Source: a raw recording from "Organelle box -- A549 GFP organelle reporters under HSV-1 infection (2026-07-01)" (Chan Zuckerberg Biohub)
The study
Live A549 human lung adenocarcinoma cells, each well carrying one GFP-tagged organelle marker, are filmed uninfected or infected with mCherry-tagged herpes simplex virus 1 (HSV-1) at MOI 3. With this marker there are 9 uninfected fields (well A3) and 16 infected fields (well B3).

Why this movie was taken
It is one uninfected control field, for comparison with infected ones; it was not chosen for what it shows and may be uneventful. Top left: GFP-tagged SLC3A2, a plasma membrane marker, as a maximum projection that may not span the cells' whole depth. Top right: label-free phase, one plane. Bottom left: the virus's mCherry channel, one plane; no virus was added here. Bottom right: Hoechst (DNA), one plane. Spinning-disk confocal, 0.351 µm per pixel. Seven frames, at 0, 3, 6, 9, 12, 15 and 18 h after virus was added to the infected wells; cells can move, divide or detach unseen between frames. Fluorescence is shown with fixed contrast and gamma 0.7, and the brightest parts can saturate. Bleaching, drift and focus are uncorrected. Fields of one well may overlap and are not independent replicates.

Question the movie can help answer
What, if anything, changes in the membrane marker, cell shape, cell number and nuclei over 18 h without virus?

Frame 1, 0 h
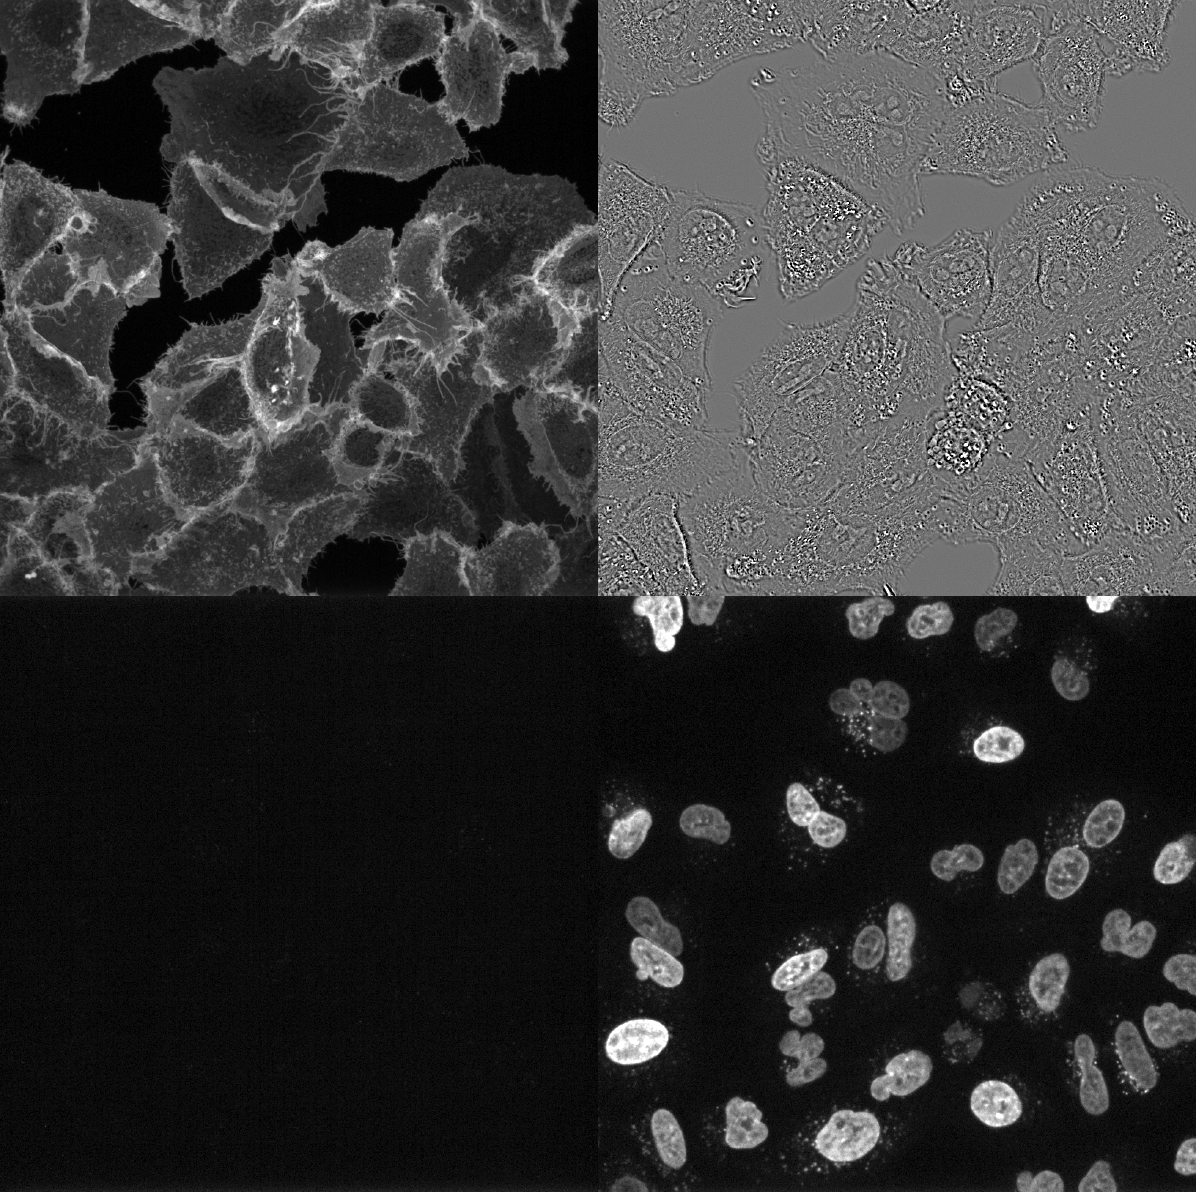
These A549 cells form an adherent, subconfluent epithelial sheet, and without virus they should keep feeding, crawling and dividing. SLC3A2 (CD98 heavy chain) is a membrane glycoprotein that pairs with light chains such as LAT1 to carry amino acids and also associates with integrins, so GFP reports where plasma membrane lies and how it folds. This field sets the baseline of shape, number and nuclear form against which HSV-1 effects can be judged.

At 0 h most cells are flat and well attached, with cell-free gaps left to spread into. SLC3A2 outlines them and is strongest at contacts and ridges, where membranes probably overlap or stand upright; thin filopodia or retraction fibres extend from edges and across neighbours. One elongated cell also holds bright puncta, possibly endocytic or secretory cargo.

Nuclei are already irregular: many are lobed, and one broad cell contains a cluster of several lobes or nuclei, so such shapes here cannot be attributed to virus. Hoechst specks beside nuclei may be dye in lysosomes or mitochondrial DNA. Two rounded, granular cells have faint, speckled Hoechst without visible condensed chromosomes; they may be dying or sitting above the focal plane. The mCherry channel is essentially dark, as expected without virus.

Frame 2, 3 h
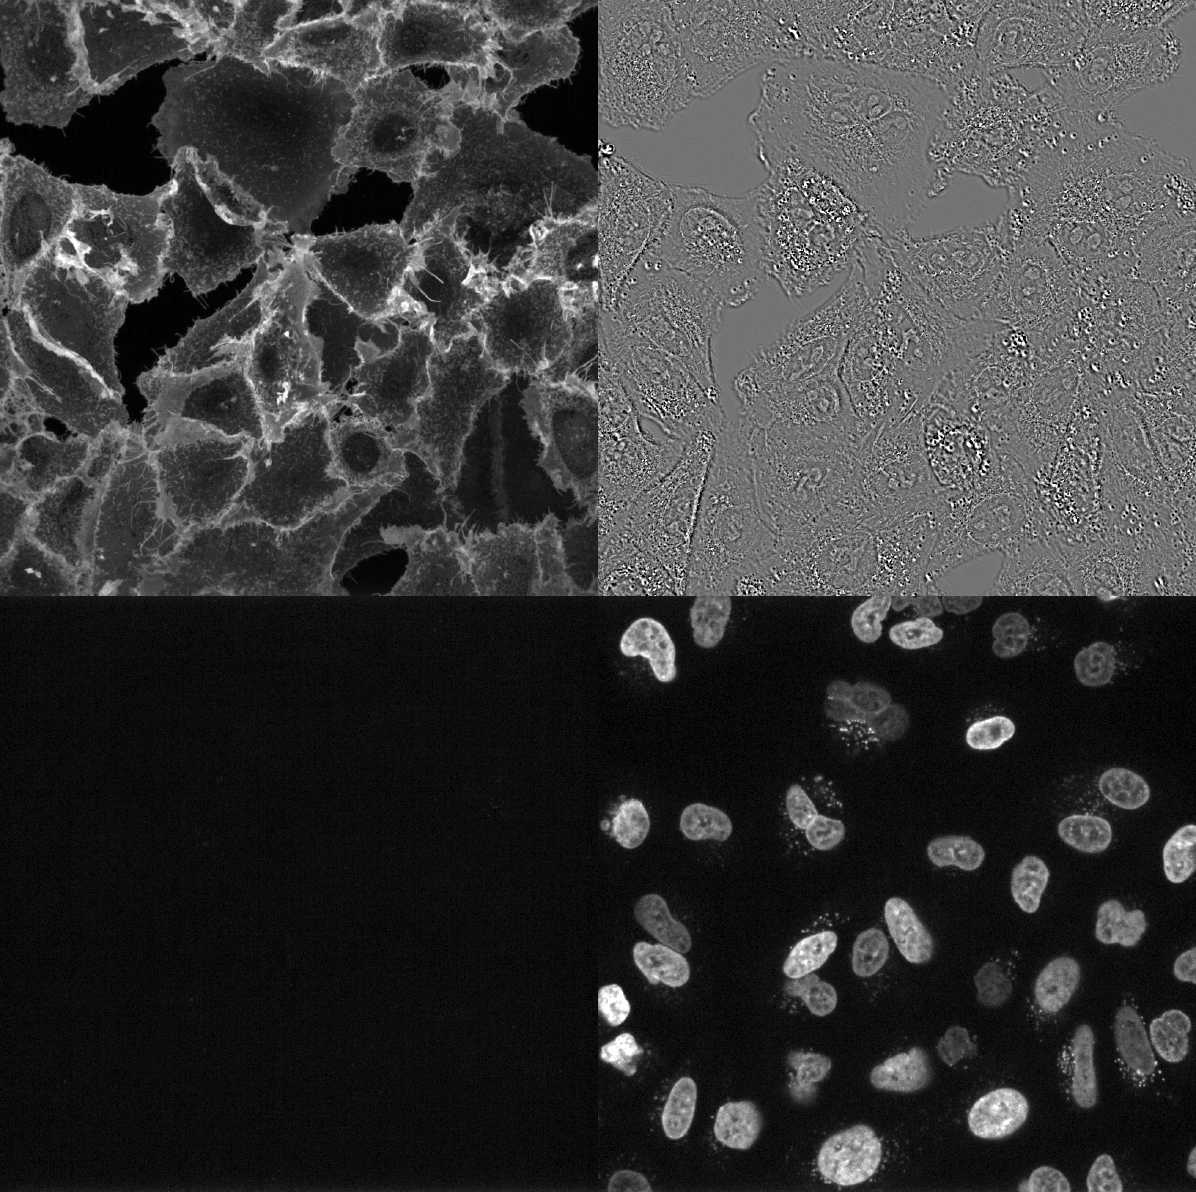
The sheet is remodelling and probably proliferating without virus. The large, bright nucleus at the left margin has been replaced by two smaller, bright, irregular ones side by side. They are most likely daughters of a division that fell between frames, although cells crawling in from outside remain possible.

SLC3A2 shows neighbours spreading and changing contacts: a flat cell has advanced into the upper-right gap, while the broad multilobed cell has lost most of the long fibres along its right side and now has a smoother margin. Brighter folds at some junctions probably reflect ruffling or overlap rather than new SLC3A2.

One of the two rounded granular cells seems to have flattened, and its nucleus is now clearer, which weakens the earlier suggestion that it was dying; its partner is still rounded. Several lobed nuclei have become smoother, so nuclear shape here changes within hours, perhaps as cytoskeletal forces shift during crawling. mCherry stays dark.

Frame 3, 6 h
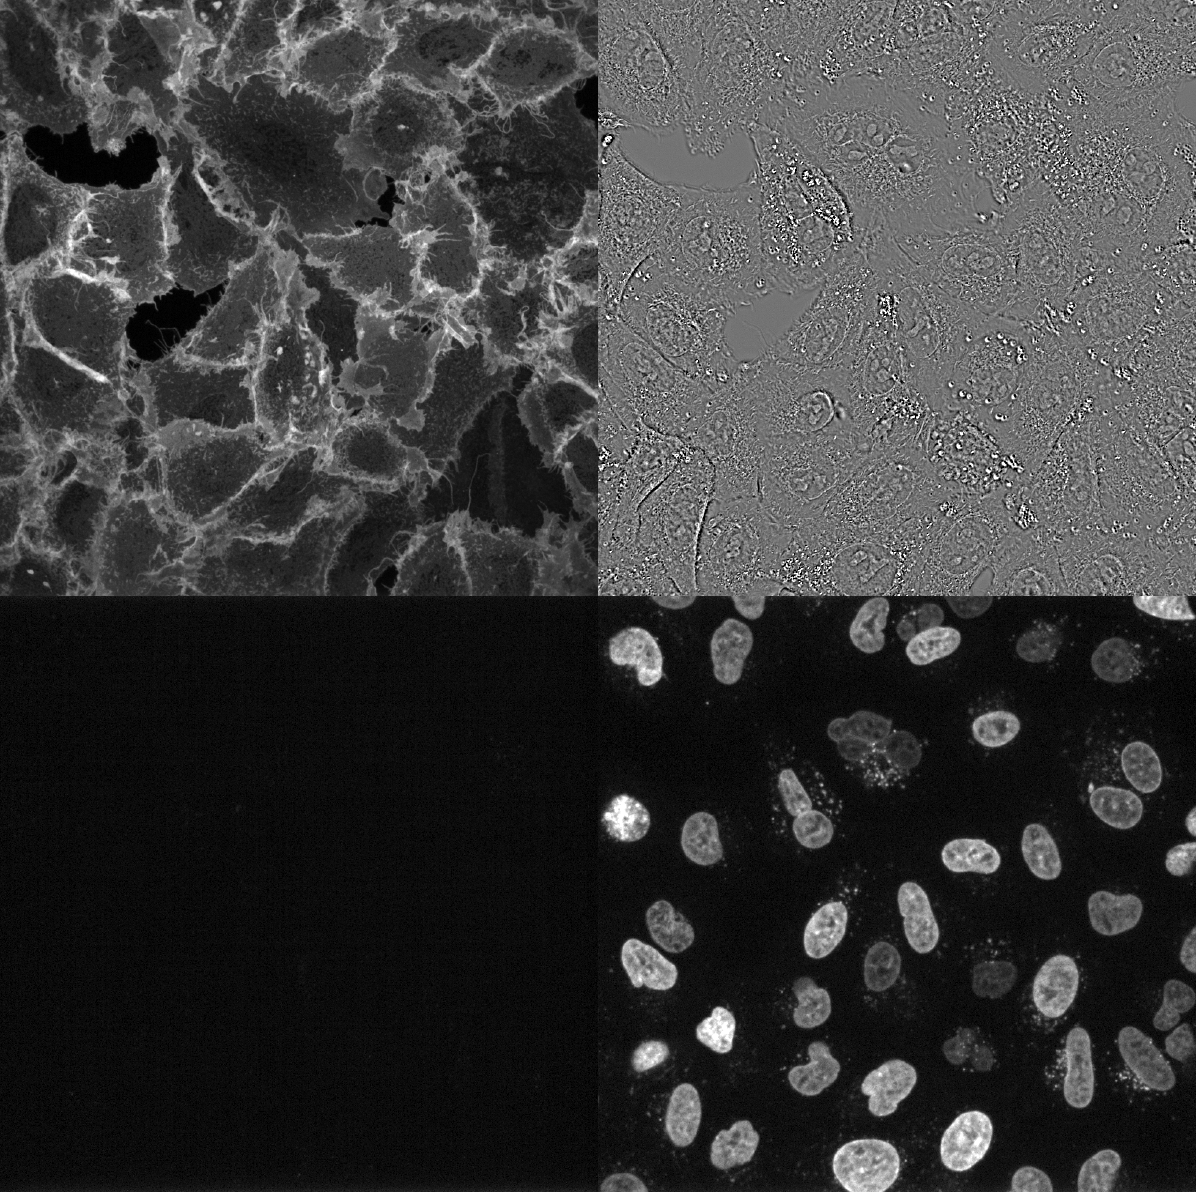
The uninfected sheet is closing its gaps, mainly by cells spreading and crawling. SLC3A2-marked margins have advanced into the openings above and below the left-central cells, and the spaces beside the broad multilobed cell and at the lower edge are nearly sealed. Lamellipodia probably drive this, with fibre-fringed fronts becoming new overlapping contacts. I see no clear metaphase or anaphase figure, so division need not explain the extra coverage.

The probable daughter nuclei have moved inward from the left margin and remain bright and separate, which fits two viable cells but does not prove they are sisters. Above them, an irregular nucleus is now round with coarse, bright chromatin, perhaps early prophase or a stress change; its cell has not rounded up.

The remaining rounded granular cell has flattened somewhat and its faint nucleus resolves into lobes, further weakening the idea of death. The elongated cell holds more large SLC3A2 puncta, suggesting endosomal or lysosomal accumulation. mCherry stays dark.

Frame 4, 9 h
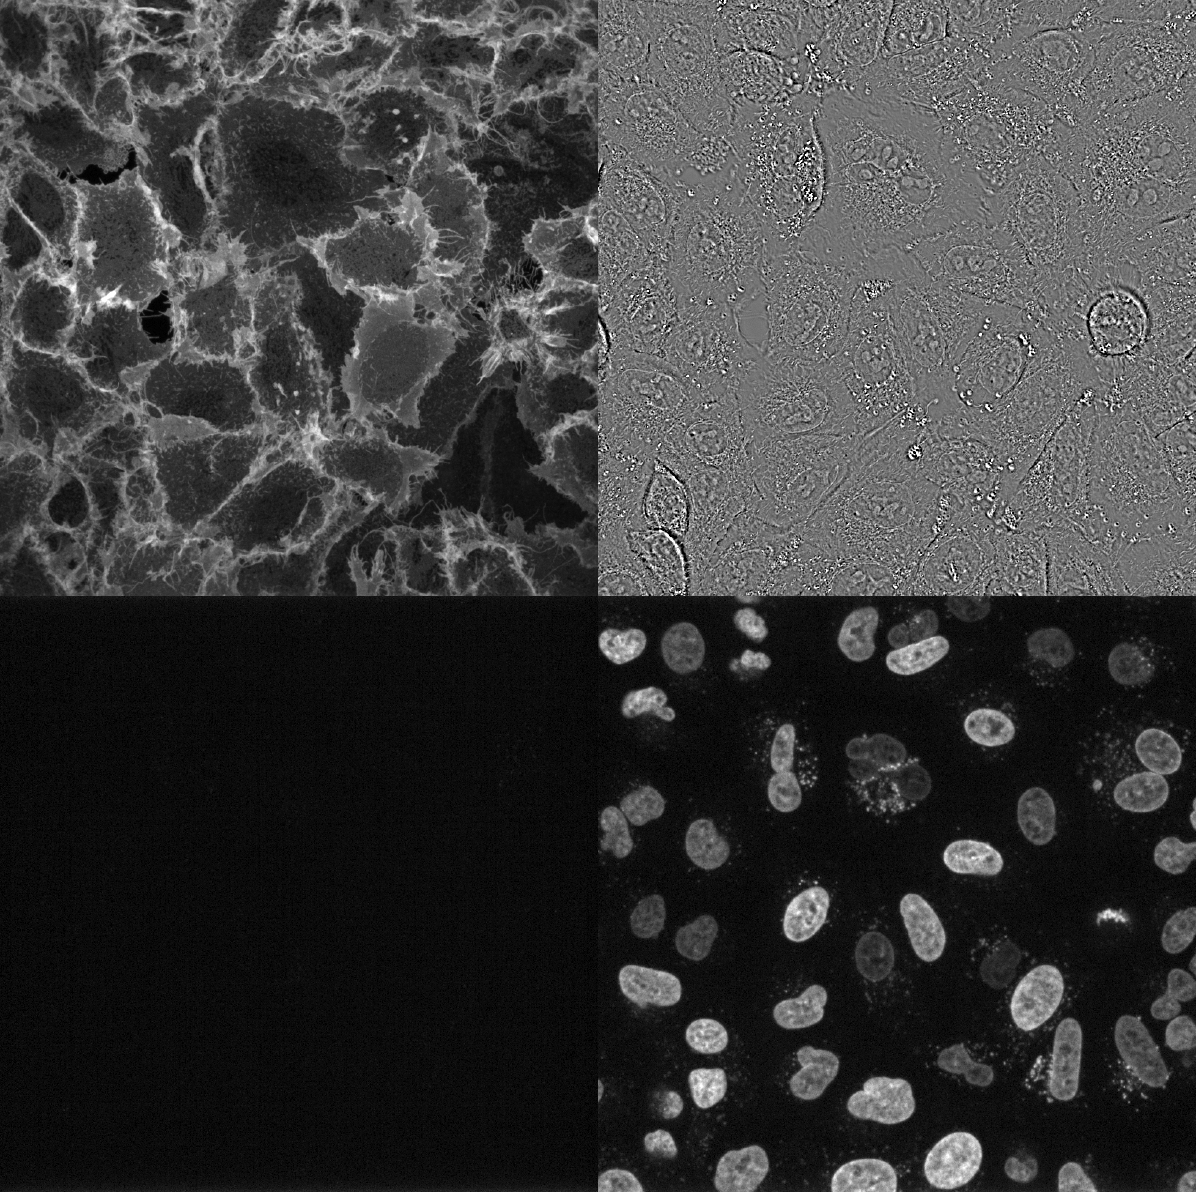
The uninfected sheet is now clearly proliferating. On the right, the cell that had a lobed nucleus has rounded up, and its Hoechst-stained DNA forms a compact, ragged bar, most likely a metaphase plate seen edge-on. SLC3A2 marks spiky fibres around it, probably retraction fibres that keep it anchored to the substrate.

The coarse, bright nucleus near the left margin has given way to two dimmer, adjacent nuclei, favouring the prophase reading over stress. Just below, one lobed nucleus also appears replaced by two of matching brightness. Paired small nuclei near the top, and another pair inside two refractile, adjoining cells at lower left, are probably recent daughters still respreading.

Continued spreading has reduced the two left-hand gaps to slivers, with division now adding cells. The elongated cell shows fewer bright SLC3A2 puncta, so the accumulation suggested at 6 h was not sustained; a cell near the upper centre now shows several. mCherry stays dark, so this rounding is mitotic, not viral.

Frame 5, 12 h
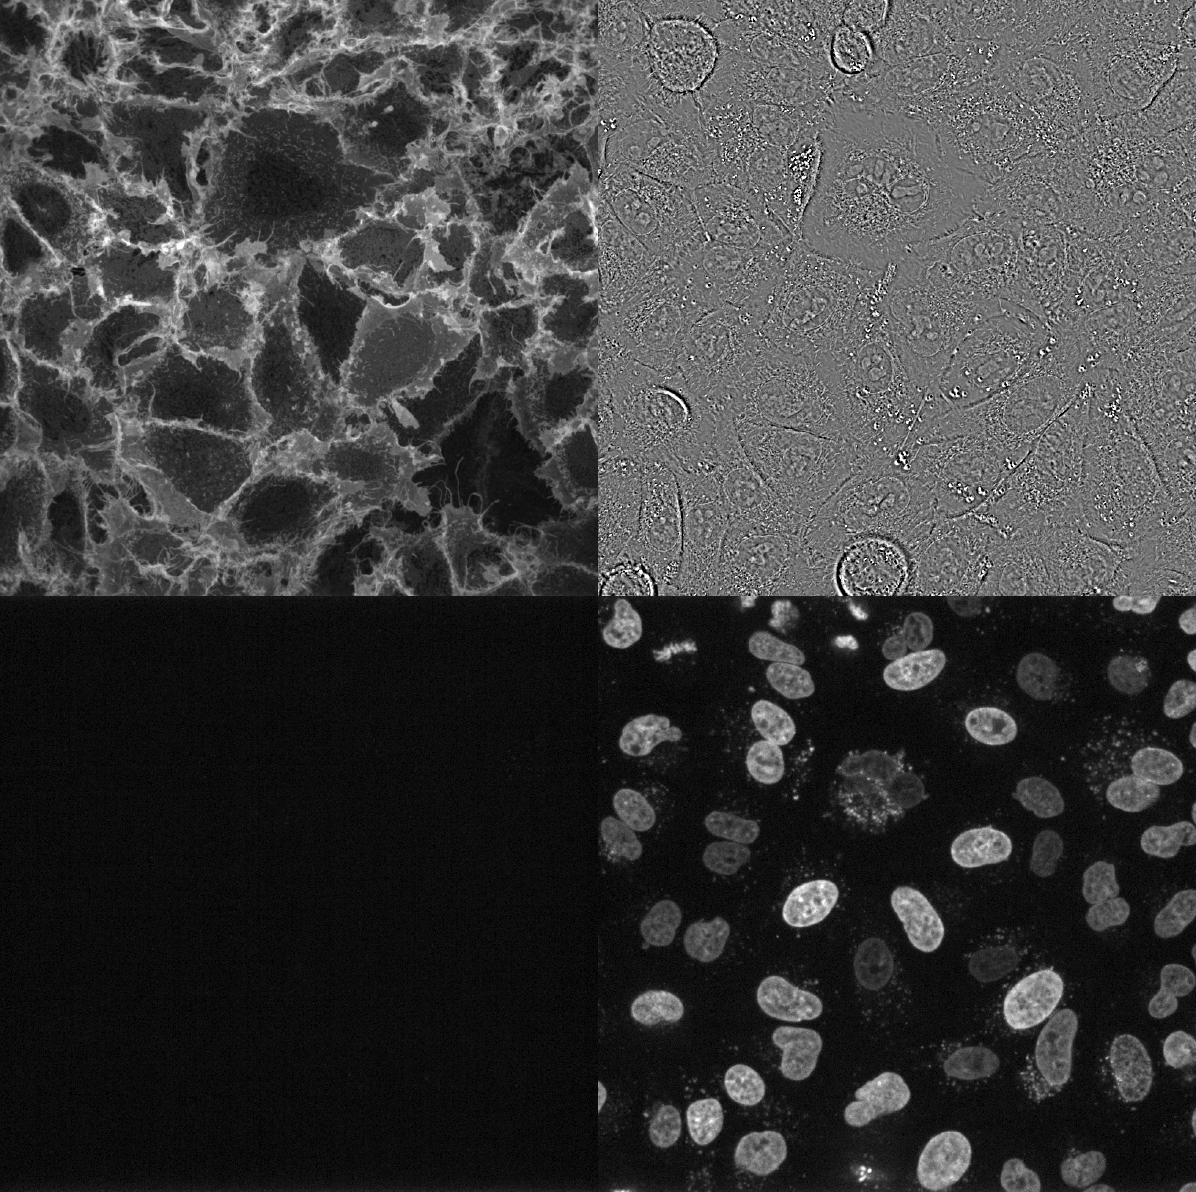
Proliferation continues and the uninfected sheet is close to confluent. The ragged chromatin bar on the right has given way to two adjacent nuclei, and their cell has flattened. This confirms the metaphase reading and shows that the later part of division, from metaphase to respread daughters, fits within one 3 h interval. A left-central nucleus has likewise been replaced by a dimmer pair.

Two more cells are now dividing. At upper left, a rounded cell holds an edge-on metaphase plate. Near the top, two compact chromatin masses lie in two small, round, adjoining cells, probably telophase. The small paired nuclei seen nearby at 9 h are now larger and smooth, as expected when daughters decondense chromatin and rebuild nuclei.

Two other cells have rounded. One at the lower edge shows only speckled Hoechst in the plane, and one cut by the lower-left edge shows no clear DNA there. Mitosis with chromosomes out of focus is likely, but death is possible. SLC3A2-marked margins have almost sealed the left-hand gaps. The broad multilobed cell remains in interphase, and mCherry stays dark.

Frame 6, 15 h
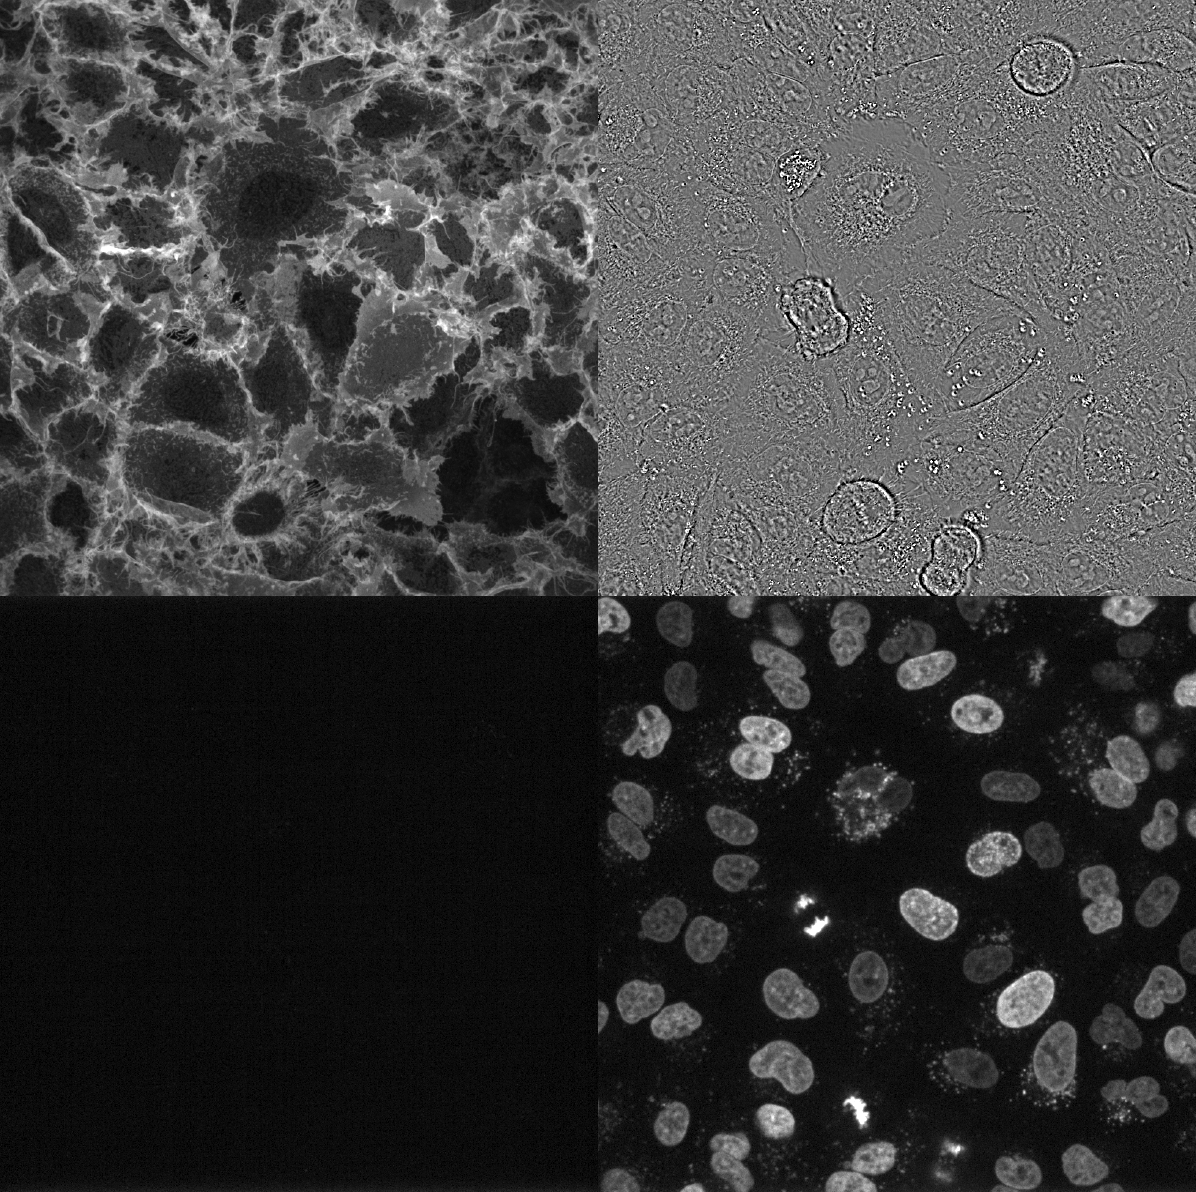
The sheet is in its busiest spell of division so far, even though it is nearly confluent, so contact has not yet visibly stopped proliferation. Four cells are in mitosis. Left of centre, a bright interphase-looking nucleus has become two compact chromatin masses in a pinched cell, so late anaphase with cytokinesis was reached within 3 h. Small fibre-bridged slits lie beside it, probably where it pulled in from its neighbours. A second pinched cell at the lower edge shows two fainter masses, probably partly out of focus. Rounded cells at lower centre and upper right hold metaphase plates; SLC3A2-marked fibres radiate around the lower-centre cell and probably keep it anchored.

The upper-left plate and top telophase have resolved into paired nuclei in flattened cells, and the rounded cell at the lower edge probably has too, favouring mitosis over death. A nucleus at lower left is now also a pair. Toward the upper-right edge, one dim nucleus has become two smaller ones, and a second new pair lies just below, probably two divisions that passed unseen.

Beside the broad multilobed cell, granules have gathered into a compact body with a thin tail. It holds Hoechst specks but no nucleus, and the granular cell's two smooth nuclei lie next to it, so it is probably displaced cytoplasm rather than a dying cell. mCherry stays dark.

